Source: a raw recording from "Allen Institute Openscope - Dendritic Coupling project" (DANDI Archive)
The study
The collection was made to ask whether coupling between distal apical dendrites and cell bodies of cortical pyramidal neurons depends on how well visual input matches predictions. Mice were habituated to Gabor sequences and natural movies, whose patterns were violated in later sessions.

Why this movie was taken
One excerpt of many, not chosen for its content. Awake head-fixed female mouse 621603 (Rbp4-Cre;Camk2a-tTA;Ai93, 157 days), free to run on a wheel; primary visual cortex. GCaMP6f in layer 5 pyramidal neurons brightens as calcium rises. Two planes recorded together: left, nominal 20 µm, aimed at apical dendrites; right, nominal 375 µm, aimed at cell bodies. Bright cells can ghost at the same spot in the other panel. Movies: 'flower' 0.8-9.8 s, 'worms' 10.8-19.8 s, 'Touch of Evil' 20.8-29.8 and 30.8-39.8 s, 'flower' from 40.8 s; all forward, blank between. Running: still until about 6.7 s, mostly 39-54 cm/s from about 9 to 33 s, slowing to rest at about 35.5-42 s, then 49 cm/s. 160 frames over 44.41 s, each averaging 3 raw frames (10.7 Hz), so brief events blur. Motion-corrected and denoised; contrast fixed separately per panel, gamma 0.7. Scale unknown; possibly rotated or mirrored. The record does not explain the horizontal bands.

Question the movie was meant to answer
How does calcium signal vary over time in each plane during familiar movies, and do changes in the two planes coincide?

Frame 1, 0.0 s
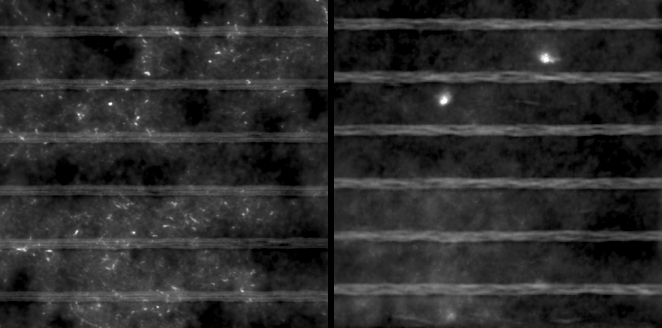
The layer 5 pyramidal neurons of primary visual cortex are being sampled at two levels. Their cell bodies lie deep, and each sends an apical dendrite up toward the pia, where it branches into a tuft. From other work, tufts receive much long-range and feedback input, while basal and perisomatic dendrites receive much of the local and feedforward drive. Backpropagating spikes and dendritic calcium spikes can link the two compartments, letting calcium enter and GCaMP6f brighten. The recording asks whether tuft and somatic calcium rise together as familiar movies play; locomotion may also change the cells' gain.

The mouse is now still, just before the first movie. In the superficial plane, scattered puncta and short segments stand out from a dim haze, as expected where an optical section cuts thin tuft branches; the larger dark patches are probably blood vessels. In the deep plane, two compact bodies are bright and a third, near the lower edge, is weak, while the close-up region has no bright soma, only faint process-like streaks. Most labelled cells there are thus probably quiet or too dim to see. One frame cannot separate active cells from those with high resting fluorescence, and superficial spots near the two bright somata's positions could be ghosts.

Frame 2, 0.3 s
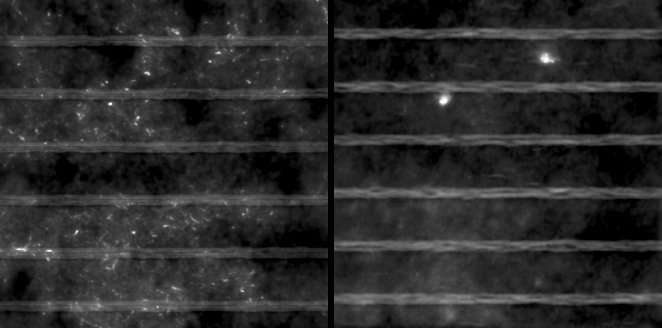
The layer 5 network shows no clear change in calcium over this third of a second, while the mouse sits still before the first movie. The two bright somata stay bright. In other work, GCaMP6f signal from a single spike falls by half within a few tenths of a second, so these cells either keep firing or have high resting fluorescence; this interval is too short to tell. The weak cell body near the lower edge looks slightly dimmer, which could be calcium being cleared but is no more than flicker on this evidence. The tuft segments keep their pattern, and apparent brightening in a few coincides with the shifted bands crossing them, so no tuft event can be paired with a somatic one.

The bands' displacement accounts for most of the change in the close-up. One correction: the faint streaks there do not stay in place between frames, so they are probably not dendrites or axons.

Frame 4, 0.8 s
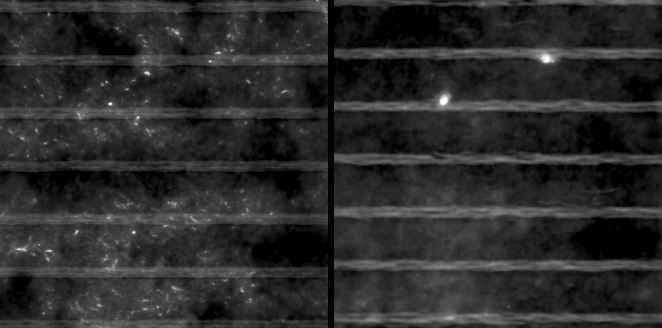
The layer 5 neurons are still at their pre-stimulus baseline: 'flower' is only now starting, and the delay from retina to cortex plus GCaMP6f's rise time leaves almost no time for a visual response to appear. This stretch is therefore best used as the resting reference, with the mouse still.

The two bright somata have now held their signal for about 0.8 s, longer than a brief spike-evoked transient should last. That favours sustained firing or high resting fluorescence, though display saturation could hide modest changes. Their small differences in outline occur as bands pass beside them, and a band now covers the weak cell near the lower edge, so its earlier dimming cannot be followed.

Tuft segments keep the same pattern, including the bright branched cluster at one side, now clear of the band. Neither compartment shows a convincing calcium event, so coupling remains untested.

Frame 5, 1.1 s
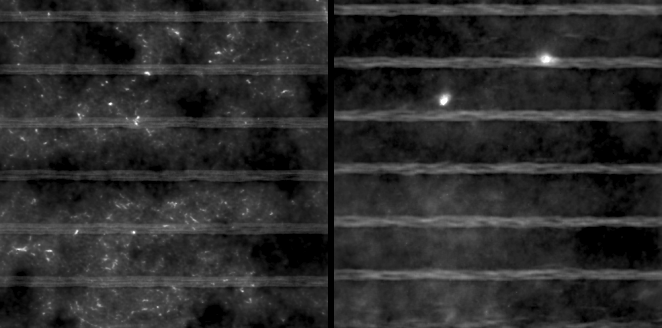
The layer 5 neurons show no clear population response about 0.3 s into 'flower', while the mouse is still at rest. Visual drive usually reaches mouse V1 within roughly 0.1 s, and GCaMP6f rises quickly enough for a strong onset burst to have begun showing by now. Its absence probably reflects sparse or weak drive to these cells; responses to later scenes remain possible, as does spiking too sparse to detect.

The two somata remain bright, and one, now clear of the bands, keeps its compact outline. That makes its steady signal more credible, without separating ongoing firing from high resting fluorescence. No new cell body lights up, and the weak one near the lower edge cannot be made out reliably.

The tuft segments, including the branched cluster, hold their pattern. The few that look brighter lie where bands now cross them, so dendritic calcium has not demonstrably risen and there is still no event to compare between compartments.

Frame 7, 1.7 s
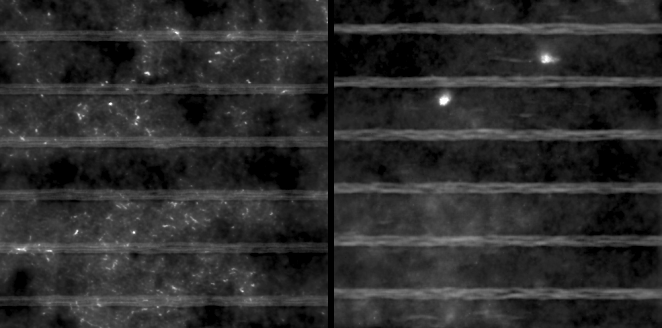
The layer 5 neurons still show no clear response about 0.9 s into 'flower', with the mouse at rest. Onset drive has had ample time to reach V1 and raise GCaMP6f signal, so a strong, synchronous response across these cells now looks unlikely. Sparse spiking, or tuning to later scenes, remains possible.

The second bright soma is now clear of the bands and still bright; its slightly reduced glow fits loss of the band's added light better than falling calcium. A faint line beside it appears only now and lies parallel to the bands, like other short streaks that come and go, so it is probably not a dendrite lighting up.

Several tuft puncta that bands crossed earlier remain bright after the bands have moved off, so their fluorescence belongs to the tissue and is steady. Both compartments therefore stay near baseline, and this shared quiet says nothing about whether they are coupled.

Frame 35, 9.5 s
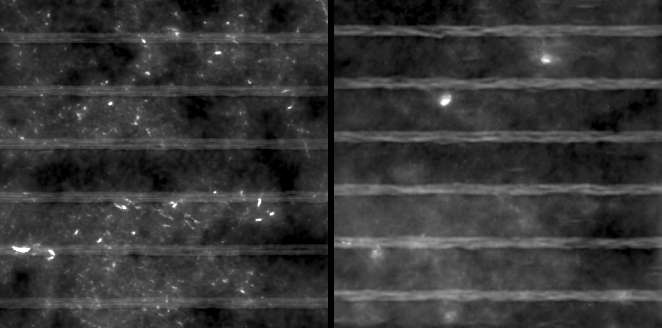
The layer 5 network leaves its quiet baseline during 'flower', and the first cell to do so starts while the mouse is still at rest. In the deep plane one soma, only just visible at 5.0 s, climbs from about 6 s, shortly before running begins near 6.7 s, and peaks at 7.8-8.1 s; a second, broader one brightens by 8.1-8.4 s. Both then fade over about a second, as GCaMP6f does after a brief spike burst. The weak soma at the field's edge also roughly doubles its signal by 8.1 s, and the surrounding haze, probably neuropil, has risen.

Tuft segments follow from 8.1 s in successive small groups, ending with the branched cluster and its neighbours at 8.9-9.5 s. Segments that flash together may be branches of one cell, since branches of a single layer 5 tuft usually share their calcium transients [PMC6974354]. The planes thus become active within the same few seconds but not in lockstep, and no tuft is traced to its soma.

Arousal, movie content or both could drive this, but running cannot explain the earliest somatic rise. Running may also shift focus, since many faint tuft segments are dimmer, though that poorly explains staggered, local flashes. The deep glow nearly opposite the branched cluster was already faintly present from about 4 s, well before the cluster flared, so it is probably not just a ghost.

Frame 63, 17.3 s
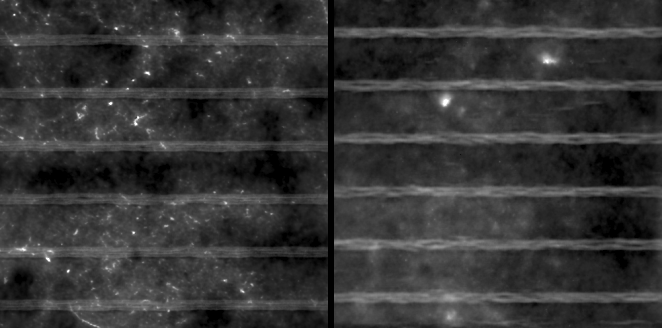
Layer 5 neurons produce a broad joint burst early in 'worms', with the mouse running fast, and then quieten. At about 11.5-12.8 s many tuft segments flare in overlapping groups, while two somata peak together at 12.0-12.6 s, one nearly opposite the branched cluster and one at the field's edge. Visual drive, arousal or soma-tuft coupling could each produce this, and no segment is traced to either soma. Sharp streaks that appear in the deep plane with the tuft flares are probably ghosts.

Later in the movie another set of branches takes over. The segments that flared late in 'flower' have dropped back, so their calcium has been cleared. A small branched segment elsewhere, first raised at 12.8 s, is still up at 17.3 s, suggesting repeated input or spiking rather than one brief event. Beside the old branched cluster, two neighbouring spots flash at 16.8-17.0 s and are fading by 17.3 s, a brief local transient, perhaps in one cell's branches.

The soma opposite that cluster is still bright at 15.6 s and weakens as the tuft spots flash. A ghost should brighten with its source, so this is more likely a real soma losing calcium, and the pair gives no sign of tight coupling.

The two bright somata stay bright. A thin, curved process near the edge becomes clearer from about 15.6 s and then holds; a small calcium rise or a slight focus shift could do this, but other fine segments nearby do not sharpen with it.

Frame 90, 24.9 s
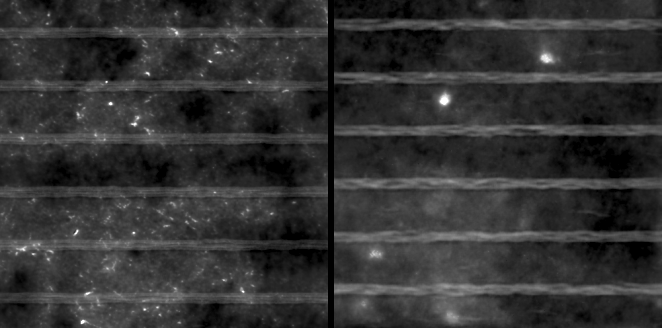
Layer 5 neurons keep passing activity from one small subset to another, with the mouse still running fast. Late in 'worms' the curved process near the edge flares along its visible length at 18.2-18.7 s and then decays, so calcium, and not just focus, governs its brightness. More tuft segments flash at about 18.7-19.3 s, and the edge soma is raised at about 19.8 s.

Around the start of 'Touch of Evil', tuft segments flash between about 20 and 22 s, the first of them before the movie begins at 20.8 s. One diffuse soma climbs from near background at 20.4 s to a peak at 21.8-22.1 s, as an onset response added to ongoing activity might look, and has faded by 24.6 s.

About 4 s into the movie, two other somata emerge by 24.0-24.3 s. One then fades slightly, while the other keeps brightening to 24.9 s, which suggests repeated spiking. In the superficial plane, two tuft segments brighten at about 24.3-24.6 s and stay bright, one of them on the path of the now faded curved process. Their calcium rise overlaps the somatic one, as backpropagating or dendritic spikes could produce, but shared input to different cells would look the same, and bands obscure the order.

The brightening soma is the one opposite the branched cluster; it rises without a comparable flare there, strengthening the case for a real cell.

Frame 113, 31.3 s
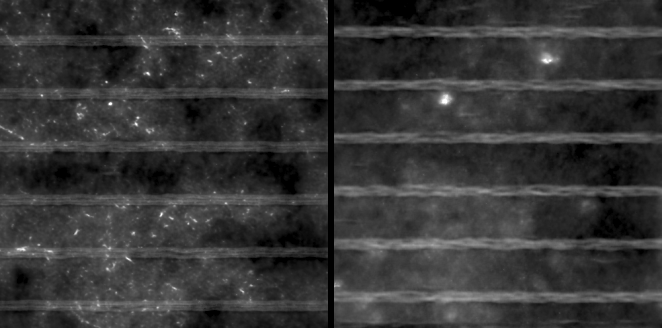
Layer 5 neurons fire one after another through the rest of the first 'Touch of Evil' and remain active in the blank that follows, with the mouse still running fast. In the deep plane, the soma that led the activity in 'flower' brightens from about 26 s and is strongest near 27 s; the edge soma then peaks near 29.0 s and falls to about a quarter of that by 30.7 s. The branched cluster flares at about 25.7-27.9 s, when the soma opposite it has already dropped from its 24.9 s height to near background, further evidence against a ghost.

In the blank, a soma in the close-up, faint at 29.6 s and then crossed by a band, is clearly brighter by 30.4 s, peaks at about 30.7-31.0 s and is slightly dimmer by 31.3 s, as after a short spike burst. Several scattered tuft segments brighten from 30.4 s, more join at 30.7 s, and most are dimming by 31.0-31.3 s.

This match in timing is consistent with linked somatic and dendritic spiking, but shared input to different cells remains possible, and it is a weaker event than the joint burst early in 'worms'. Both rises precede the repeat at 30.8 s, so they could be an offset response, running-related or spontaneous activity, but not a response to the repeat.

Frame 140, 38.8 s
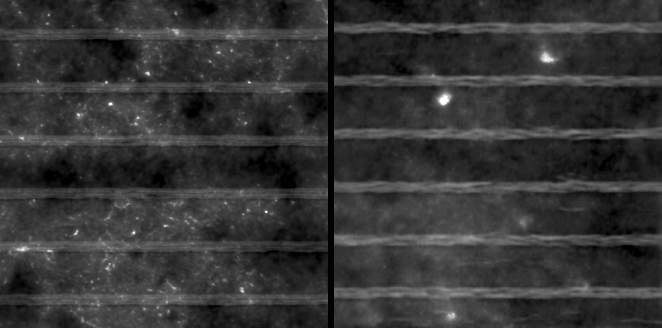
Layer 5 somata and tufts part company during the second 'Touch of Evil'. A soma at the field's edge, one that also fired early in 'worms', flares at 32.1-32.7 s while the tuft plane is nearly quiet; about a second later, at 33.0-33.8 s, a group of tuft segments flares after that soma has largely dimmed. The soma opposite the branched cluster is active at 32-33 s and peaks again at about 35.2-35.5 s, as the mouse comes to rest.

With the mouse at rest, another soma is slightly raised by 36.0-36.3 s, strong at 37.1 s and near background by 38.8 s, so running is not required for these transients. This is the cell that peaked near 27 s; both peaks fall about 6-6.5 s into 'Touch of Evil', once during running and once at rest. The weaker edge soma that peaked near 29.0 s also brightens at 38.5-38.8 s, again about 8 s into the movie. These two cells may therefore prefer particular scenes, though two showings are few.

The tuft segments show no matching change at 37-38.8 s. These somata's tufts may lie outside the imaged section, or their spikes may have raised little distal calcium; in other work layer 5 tufts showed only about 60% as many transients as their somata [PMC6974354].

The fine tuft pattern of the first rest period has not returned, so a focus shift that simply follows running is not supported. One persistently bright soma now looks fuller, which either calcium or focus could explain.

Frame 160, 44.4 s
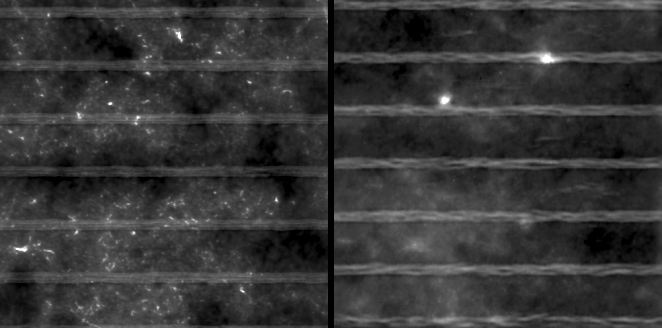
Tuft branches of layer 5 neurons now flash in sequence, about 1.7-3.6 s into the second 'flower' and just after running resumed. Within the branched cluster, a side branch leads at 42.5-42.7 s and dims as the main part becomes strong at 43.0-43.6 s; a nearby spot flares at 43.6-43.9 s, and a distant segment peaks at 44.1 s. This staggering argues against one tuft-wide event and fits brief dendritic or spike-linked calcium entry in separate cells.

In the deep plane, a sharp streak at nearly the cluster's position appears and fades with it, so it is probably a ghost, unlike the broader glow I argued was a real soma. The diffuse soma that followed the first riser in the first 'flower' is raised from about 42.5 s and stays faintly so to the end. Another diffuse soma is visible at 43.6-44.1 s, and the soma that peaked at 37.1 s is just starting to brighten at 44.1 s. Bands hide parts of these signals, so none can be matched to a tuft.

The compact edge soma that peaked at 38.8 s has returned to background. Its decline began by 39.1 s, with the mouse still at rest, so falling calcium explains it better than a running-related focus shift. With movie and running overlapping, the cause of the new activity stays unresolved: both planes are active, but coupling is unproven.

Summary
Layer 5 pyramidal neurons receive input at perisomatic dendrites and, through an apical dendrite, at a tuft near the pia; backpropagating and dendritic spikes can link the two. At rest before the first movie and through about 0.9 s of "flower", neither plane showed a convincing event (0-1.7 s). Faint somatic signals appeared at about 4-6 s, still at rest, and grew around running onset: somata peaked at 7.8-8.4 s and tuft groups flashed in sequence from 8.1 s, with the branched cluster strong at 9.2-9.5 s. Different small subsets then took over during "worms", "Touch of Evil" and blanks, with the broadest joint bursts at about 11.5-12.8 and 20.7-22.1 s. With the mouse at rest, one soma fired at 37.1 s and another at 38.5-38.8 s, so activity did not require concurrent running. The cluster flashed again at 43.0-43.6 s in the second "flower". Overall, calcium suggests sparse firing, rotating among cells, rather than population-wide surges.

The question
Partly answered. Both planes vary by brief, sparse transients in changing cells and branches, over neuropil that rises modestly. Both move from quiet to active around 7-9 s, and transients overlap at 8.1-9.5, 11.5-12.8, 20.7-22.1, 24.3-24.9 and 30.4-31.0 s, the last beginning in a blank. Coincidence is incomplete: within running, the summed activity of the two planes did not covary beyond chance, one soma flared at 32.1-32.7 s with almost no tuft change, and the somata firing at 37.1 and 38.5-38.8 s had no tuft counterpart. Tuft flashes also leave weak ghosts, slightly displaced, in the deep plane, including the streak at 43.0-43.6 s. In other work, single layer 5 neurons in V1 show strong soma-tuft coupling, with some somatic events lost before the tuft [PMC6974354]. Here no tuft was traced to its soma, so overlap could reflect coupling, shared input or arousal, and mismatches may come from different cells. Bands hide onsets and 3-frame averaging blurs order. Coupling and visual causation remain unproven.

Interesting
First, two somata repeat their timing in the two "Touch of Evil" showings: one peaks about 6-6.5 s in (near 27 and 37 s), the other about 8 s in (near 29 and 38.8 s). Each fired once with the mouse running and once at rest, so scene preference is more likely than locomotion. Confidence is moderate: there are only two showings, both cells also fired in other movies, and other somata did not repeat. Many repeats, sorted by running, would test it.

Second, the soma opposite the branched cluster peaks about 4-4.5 s into both showings (about 25 and 35 s), with further bouts near 10, 12-16 and 32-33 s. Its strong bouts lie between running onset and the moment the mouse came to rest, so scene, locomotion or both may set its gain. Confidence is low, since it was faintly active at rest near 4-6 s and silent for long stretches of running. Repeating movies at rest and running, with a calcium-independent reference label, would separate these.

Third, two compact somata stayed bright throughout, through rest and running, one of them looking fuller at 37-42 s. They may have high resting calcium, excess indicator or sustained firing. That they never went dark is certain; the cause is not, and saturation may hide changes. Unsaturated traces, depth stacks and targeted electrical recording would distinguish these and identify ghosts.

